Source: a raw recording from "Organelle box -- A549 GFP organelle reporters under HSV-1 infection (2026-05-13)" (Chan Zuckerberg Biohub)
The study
Live human lung adenocarcinoma cells (A549), each well carrying one of eight GFP-tagged organelle markers, were left uninfected or given mCherry-tagged herpes simplex virus 1 (HSV-1) at MOI 3 and imaged every 3 h on a spinning-disk confocal.

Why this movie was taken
It is one of 16 fields of infected well C5 with the RAB11A marker; 9 uninfected fields come from well D5. The collection records organelles, cell shape, nuclei and viral signal together over time. Nobody chose this field for what it shows, and it may be uneventful. Top left: GFP-RAB11A (recycling endosomes), a maximum projection that may not span the cells' whole depth. Top right: label-free phase reconstructed from brightfield, one plane. Bottom left: the virus's mCherry, which fills infected cells, one plane. Bottom right: Hoechst (DNA), one plane. There are 8 frames, at 0, 3, 6, 9, 12, 15, 18 and 21 h after virus addition; 0.352 µm per pixel. Contrast is fixed, with gamma 0.7 for fluorescence; the brightest parts can saturate. Bleaching, drift and focus are uncorrected. Cells can move, divide or detach unseen between frames. Fields of one well may overlap and are not independent replicates.

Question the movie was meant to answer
Do the RAB11A signal, cell shape, nuclei and viral mCherry change over 21 h after virus addition, and if so when and in which cells?

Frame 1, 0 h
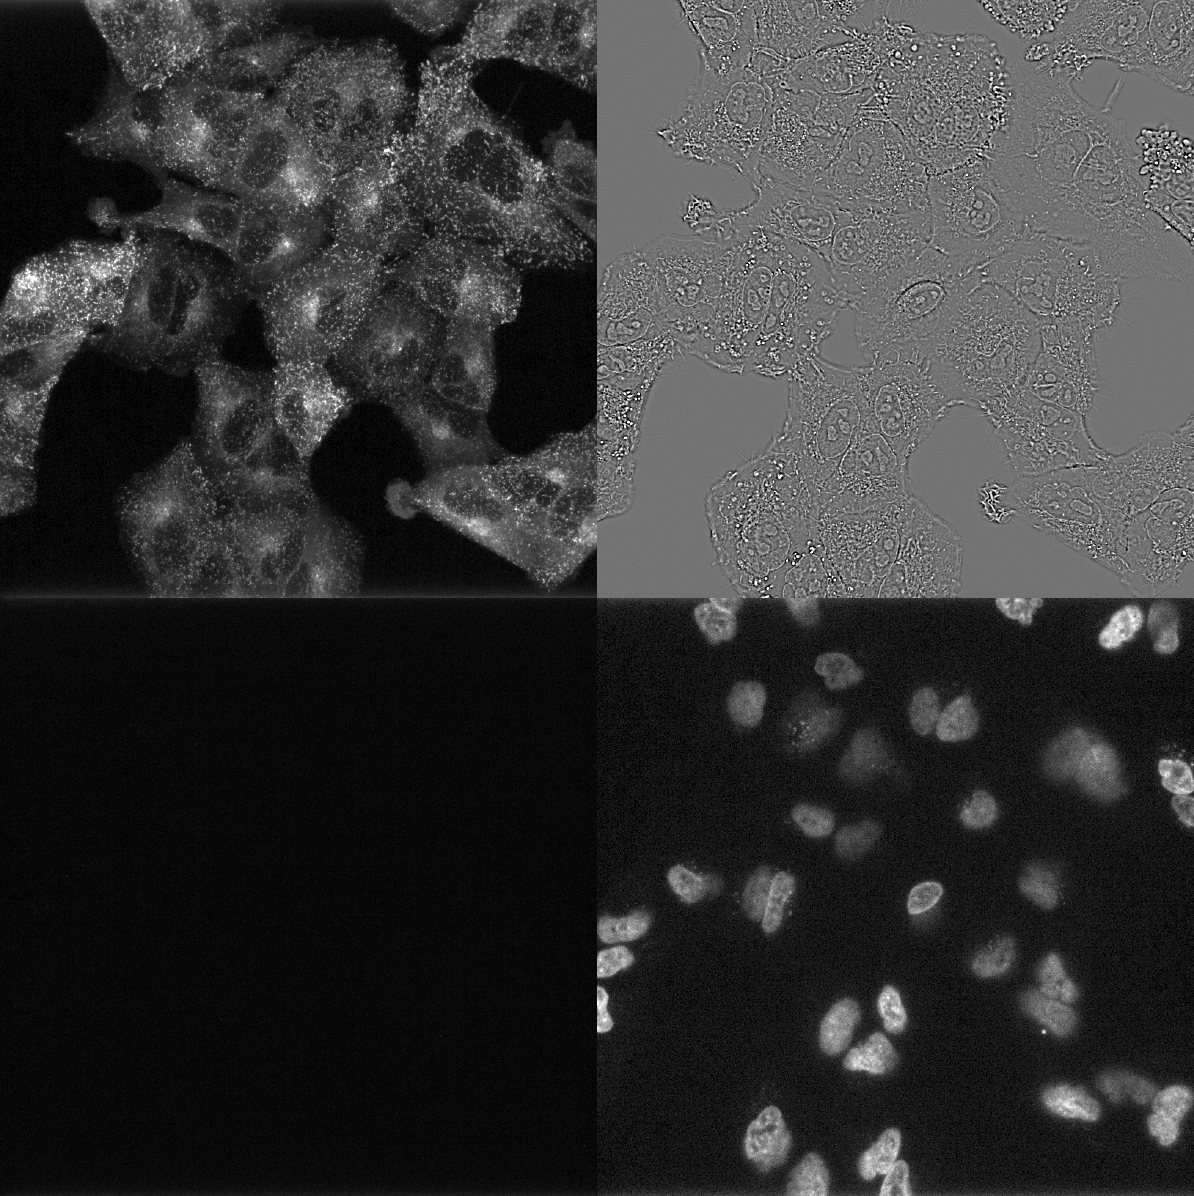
These A549 cells are lung epithelial tumour cells that grow as flat, adherent islands, and at 0 h they show no sign of viral gene expression. RAB11A is a small GTPase on recycling endosomes, which gather near the centrosome and return internalised receptors and membrane to the surface along microtubules and actin. GFP-RAB11A fits that layout here: many cells hold a bright cluster beside the nucleus, with puncta scattered out to the periphery and dark nuclei. Expression and clustering differ between neighbours, so each cell is best compared with itself later.

The experiment asks what HSV-1 does to this system. In other work, the virus delivers its genome to the nucleus, replicates there and acquires its final envelope from cytoplasmic membranes, with recycling and trans-Golgi compartments among the proposed sources. The mCherry should report viral gene expression, which needs hours; its absence now cannot tell which cells have taken up virus.

Most cells are spread and in contact, with clear nucleoli. Hoechst shows mostly smooth, oval interphase nuclei, some paired closely enough that the cells may be binucleate; the blurred ones probably lie off the focal plane. A few granular or rounded cells at island edges already look stressed, too early to blame on viral replication.

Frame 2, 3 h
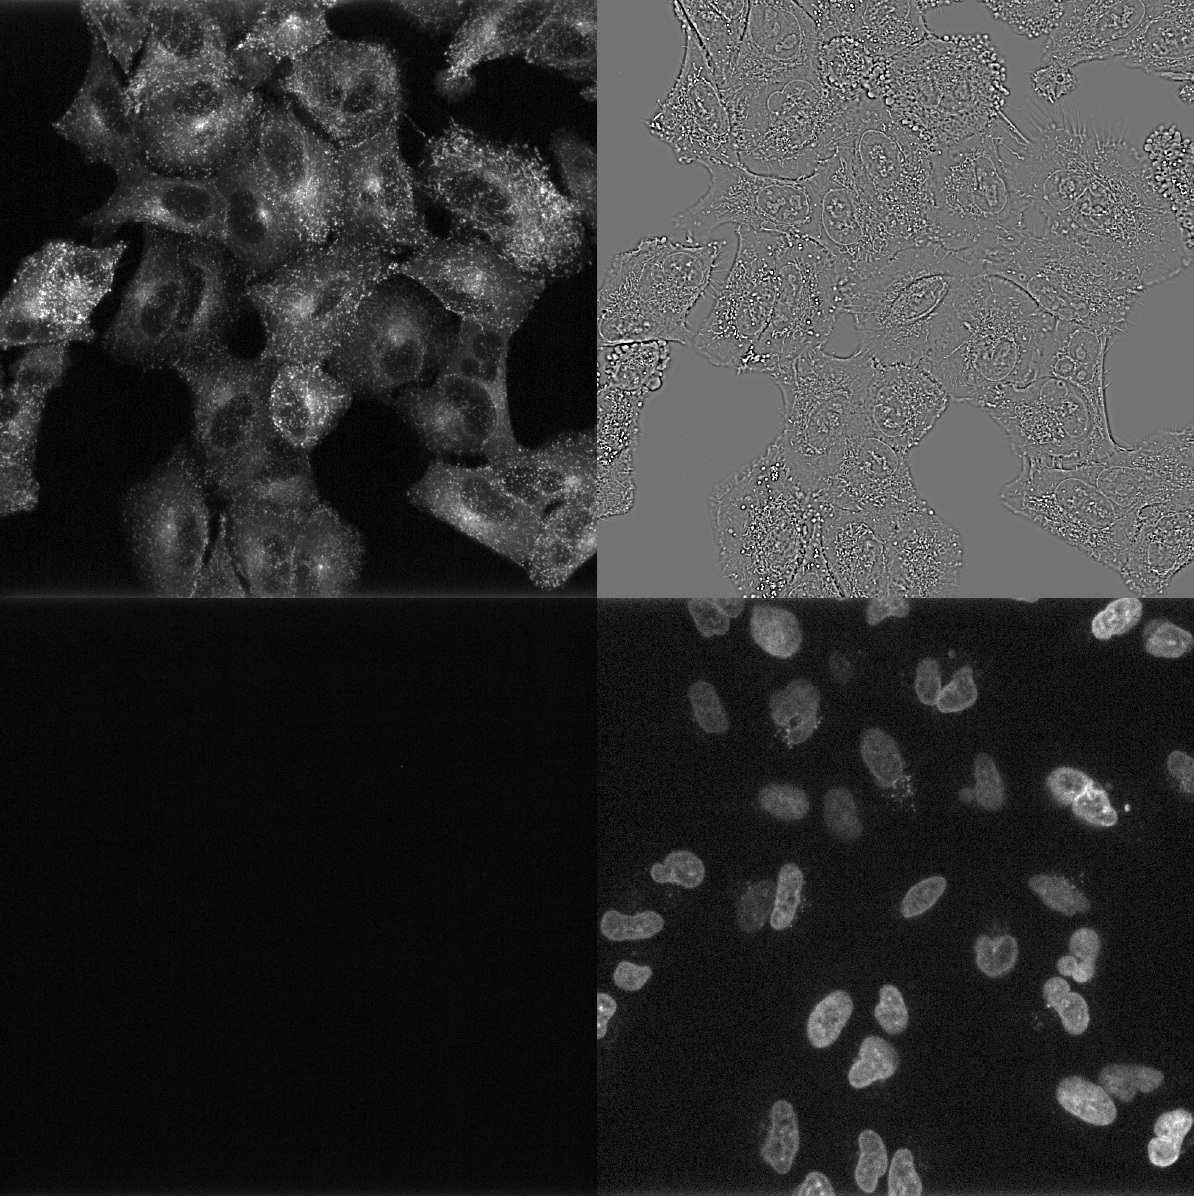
The cells are remodelling their shape and contacts, but no mCherry rises above background, so the system is still before detectable reporter expression. In other work HSV-1 immediate-early genes are already active by about now, so infection may be under way unseen, with mCherry still too scarce or immature to detect.

The large binucleate-looking cell at the island's right side has pulled its margin inward, leaving fine retraction fibres anchored to the substrate and its RAB11A puncta packed into a smaller area. At the left, a RAB11A-rich cell has drawn away from its neighbour. Ordinary actomyosin-driven migration could explain both; an early virus effect is possible but unproven. Most cells keep their perinuclear recycling cluster and scattered puncta.

Several nuclei now look notched or lobed, yet many were blurred at 0 h, so sharper focus may reveal existing shapes. The DNA shows no consistent condensation or marginalisation. Hoechst-positive specks beside some nuclei, already present at 0 h, are probably dye in lysosomes or extranuclear DNA.

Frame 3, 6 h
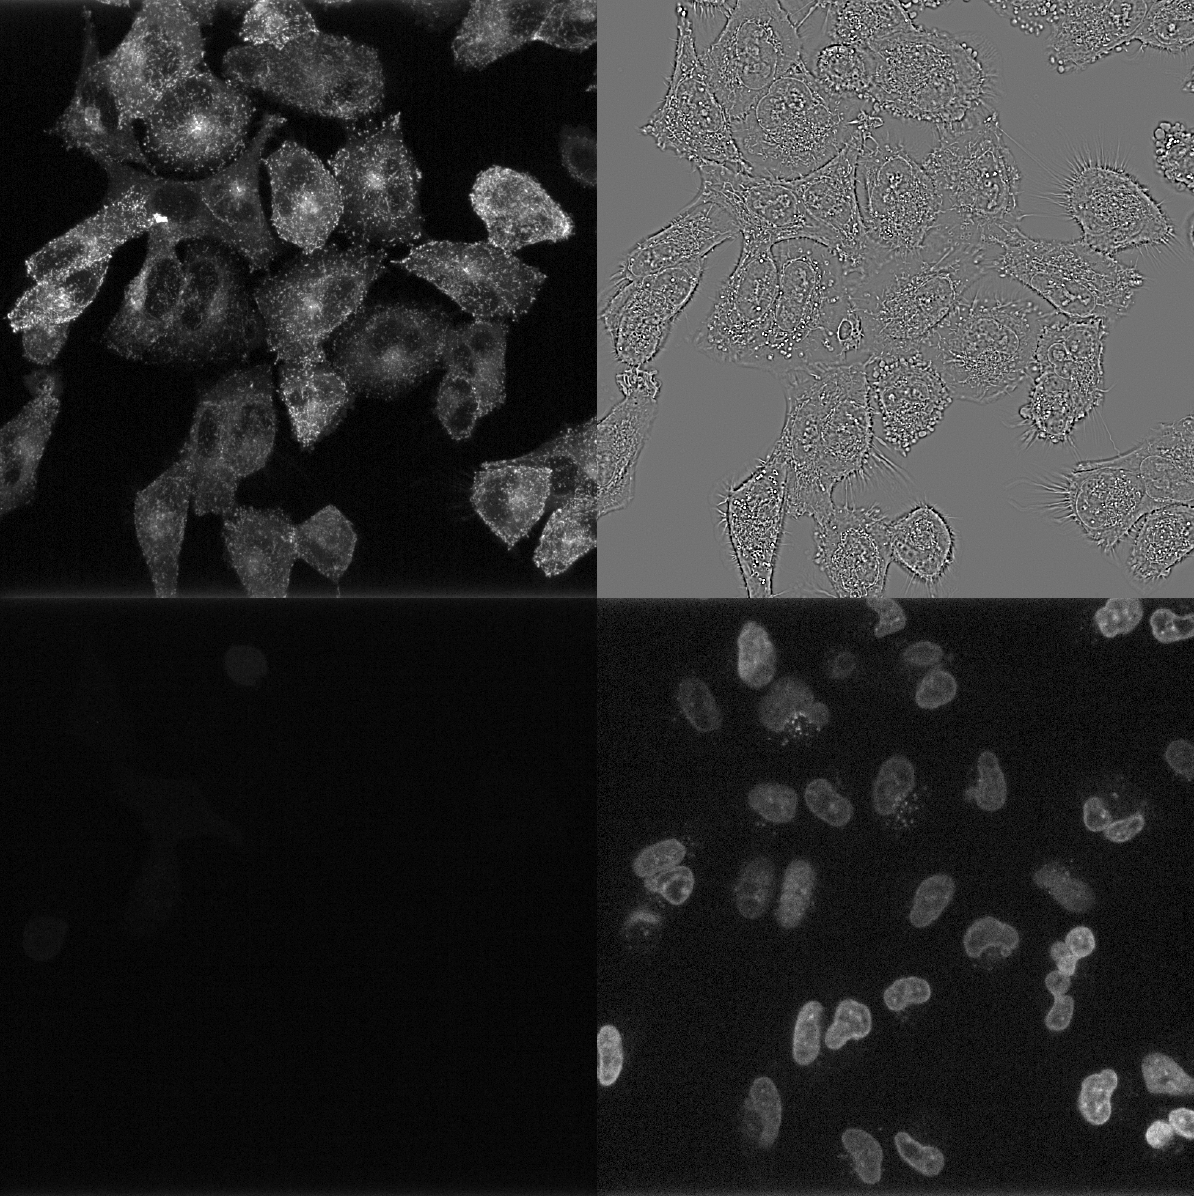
Viral gene expression has now become detectable, as faint mCherry in about five cells: the small rounded cell at the top of the island, a cell at the left edge, and, more weakly, three cells in the left part of the island, two of them adjoining. Late or uneven detection probably reflects differences in virus dose, entry and reporter build-up, so dark neighbours are not necessarily uninfected.

The wider change is contraction. Cells have narrowed and gaps have opened, cutting the covered area from about 73% of the field at 0 h to 59%, and many margins, including the large binucleate-looking cell's, have retracted onto fringes of substrate-anchored fibres. Cells in uninfected fields spread and closed gaps over the same hours, so the contraction goes with the infected well. In other work HSV-1 weakens adhesion and remodels actin, but most retracting cells here lack visible mCherry, so either infection is still undetected in them or they respond to signals from neighbours or to something else in this well.

RAB11A still forms perinuclear clusters in many cells, while puncta look denser and line some edges. Cell compaction could crowd them without any change in recycling. Nuclei remain notched or lobed; only a few begin to show a Hoechst rim.

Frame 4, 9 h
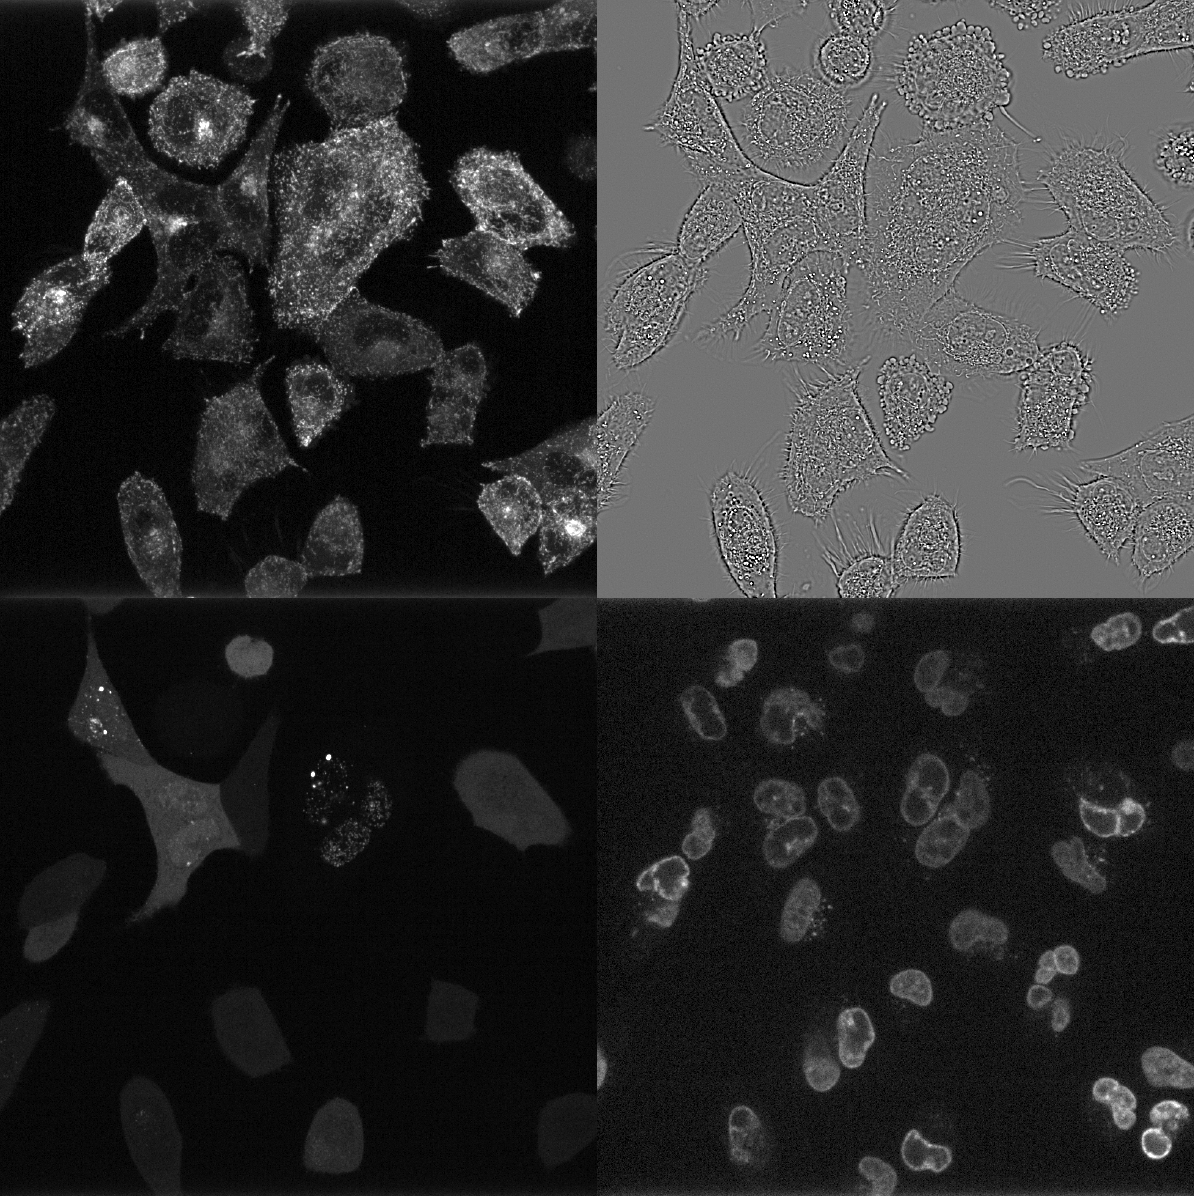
Infection has moved from first expression to widespread reporter production and, apparently, cell fusion. More than a dozen cells now carry mCherry at very different levels, consistent with asynchronous infection. In the island centre, three adjoining RAB11A-rich cells appear to have become one large cell with three nuclei and no visible internal borders, probably through viral fusion glycoproteins such as gB, though fusion itself fell between frames. Their nuclei, 33–45 µm apart at 6 h, now lie together at 17–18 µm, so something has already drawn them to a shared centre. The two adjoining cells faintly positive at 6 h now share brighter, continuous mCherry around two nuclei, and may already have been joined.

In that central syncytium, mCherry forms specks inside the nuclear outlines instead of filling the cell, perhaps from protein gathering at nuclear assembly sites or aggregates. About a quarter of nuclei, many in mCherry-positive cells, now show a Hoechst rim around a cleared interior, as expected when replication compartments push chromatin aside (PMC6832731); uninfected nuclei do not show this at the same time.

The central syncytium's RAB11A is dispersed puncta with weaker clusters, suggesting its recycling compartments have mixed and spread; other cells keep clusters. Dark cells also contract, so visible mCherry does not predict rounding.

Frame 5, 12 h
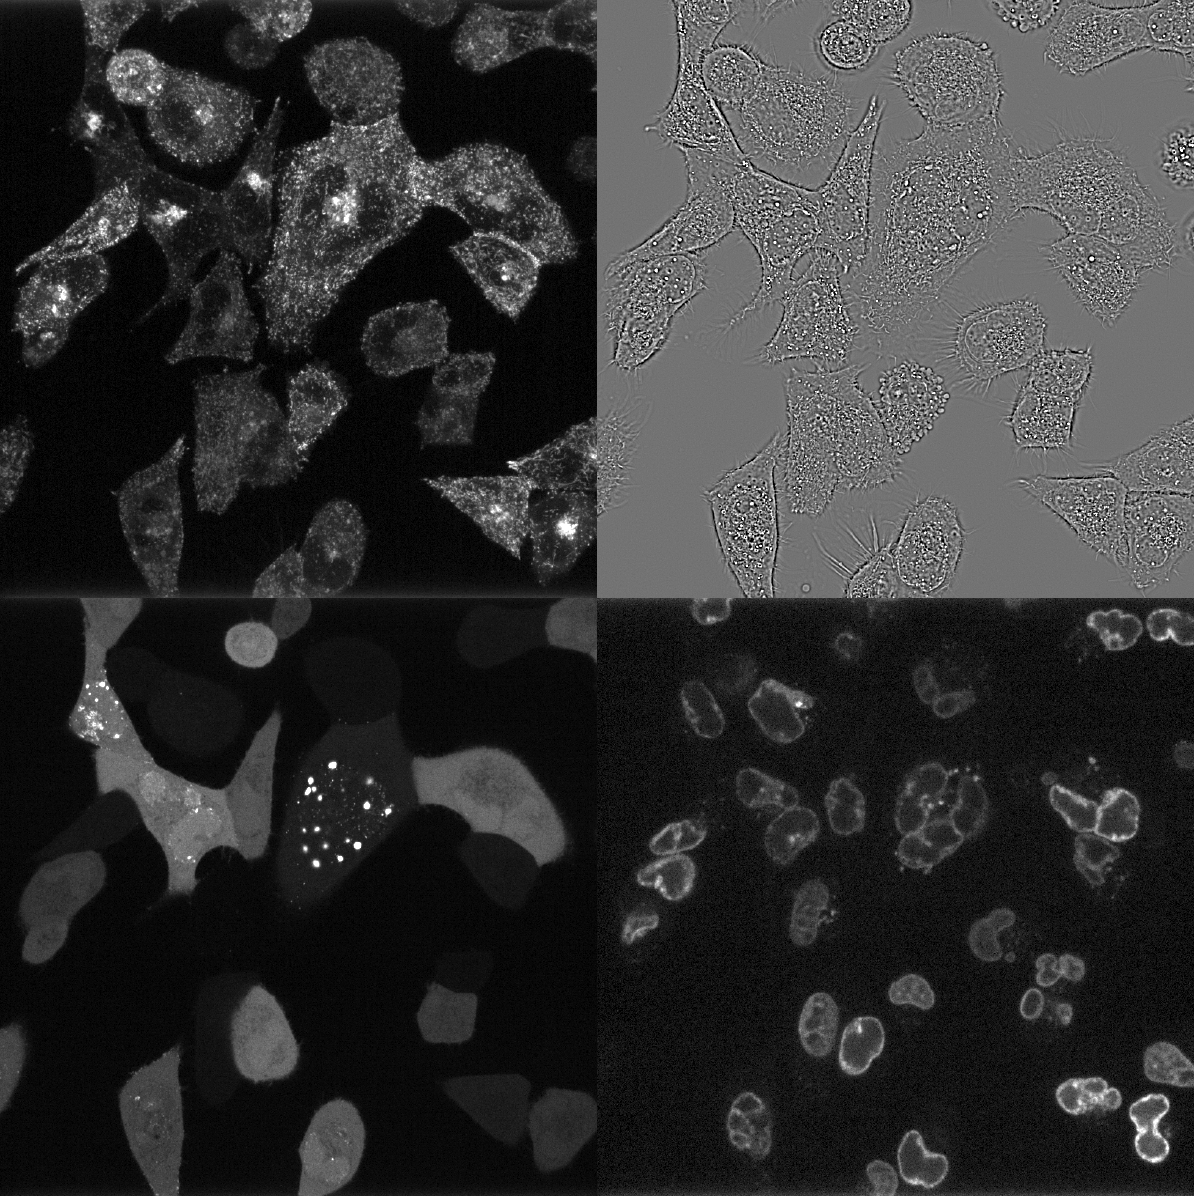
Infection is now well into its replicative phase. mCherry has brightened in most positive cells and appears faintly in several that were dark, including the round cell above the central syncytium. About a third of nuclei now show Hoechst rims around cleared pockets, consistent with expanding replication compartments.

In the central syncytium, fine mCherry specks have given way to fewer, larger foci within all three nuclear outlines, a larger share of them at the rim, with a faint cytoplasmic signal. Viral protein has probably accumulated or coalesced, but the foci could be assembly sites or aggregates. The three nuclei, already together at 9 h, now surround a bright RAB11A cluster, so the endosomes' dispersal at 9 h was temporary and they regathered only after the nuclei had met; dynein pulling along shared microtubules is a likely cause. In the upper-left cell of the left network, a cytoplasmic mCherry patch overlaps the RAB11A cluster beside the nucleus, which hints at, but does not prove, virus using recycling membranes.

The contraction has stopped rather than reversed: cells still cover only about half the field, as at 9 h. Some cells have flattened, with fewer blebs and retraction fibres, most clearly the bright right-hand cell. The syncytium touches that brighter neighbour, yet the sharp mCherry step argues against open fusion.

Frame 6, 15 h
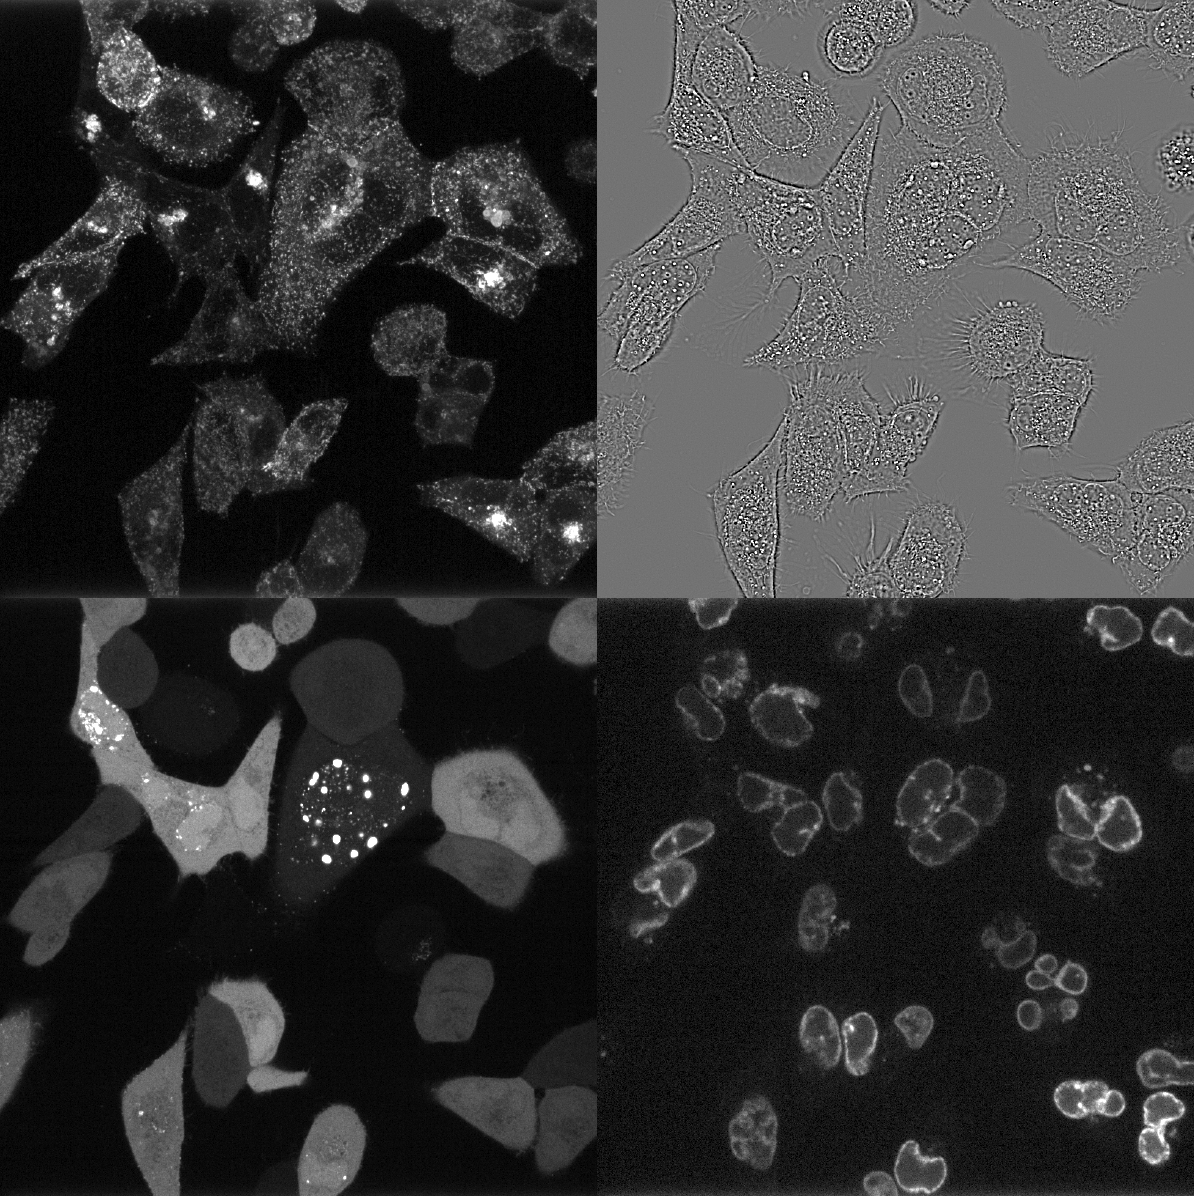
Infection is spreading through reporter level and newly responding cells. In the left network, the spindle-shaped cell that was dimmer at 12 h now matches its neighbour's mCherry. The small pair below and right of the central syncytium has also evened out, but RAB11A and the label-free image still show a border between its halves. Independent catch-up explains these matches best; mixing of cytoplasm would need that border to be open. The left network's RAB11A clusters stay separate, which fits unjoined cells.

Later-responding cells brighten too, including the round cell above the central syncytium, which keeps a sharp border with it. The round cell attached to the small pair, dark at 12 h, gains its first mCherry specks over the nucleus. Puncta also begin to line the margins of two dim cells, beside and below the left network, perhaps attached virus.

In the syncytium, mCherry foci have enlarged and its three nuclei look rounder with thin Hoechst rims, consistent with replication compartments expanding, though focus may contribute. Its RAB11A cluster has loosened into an arc between the nuclei. Elsewhere, clusters intensify: the bright right-hand cell gains large rounded RAB11A bodies, perhaps swollen endosomes, in a region where mCherry shows small dark gaps. The response is not uniform.

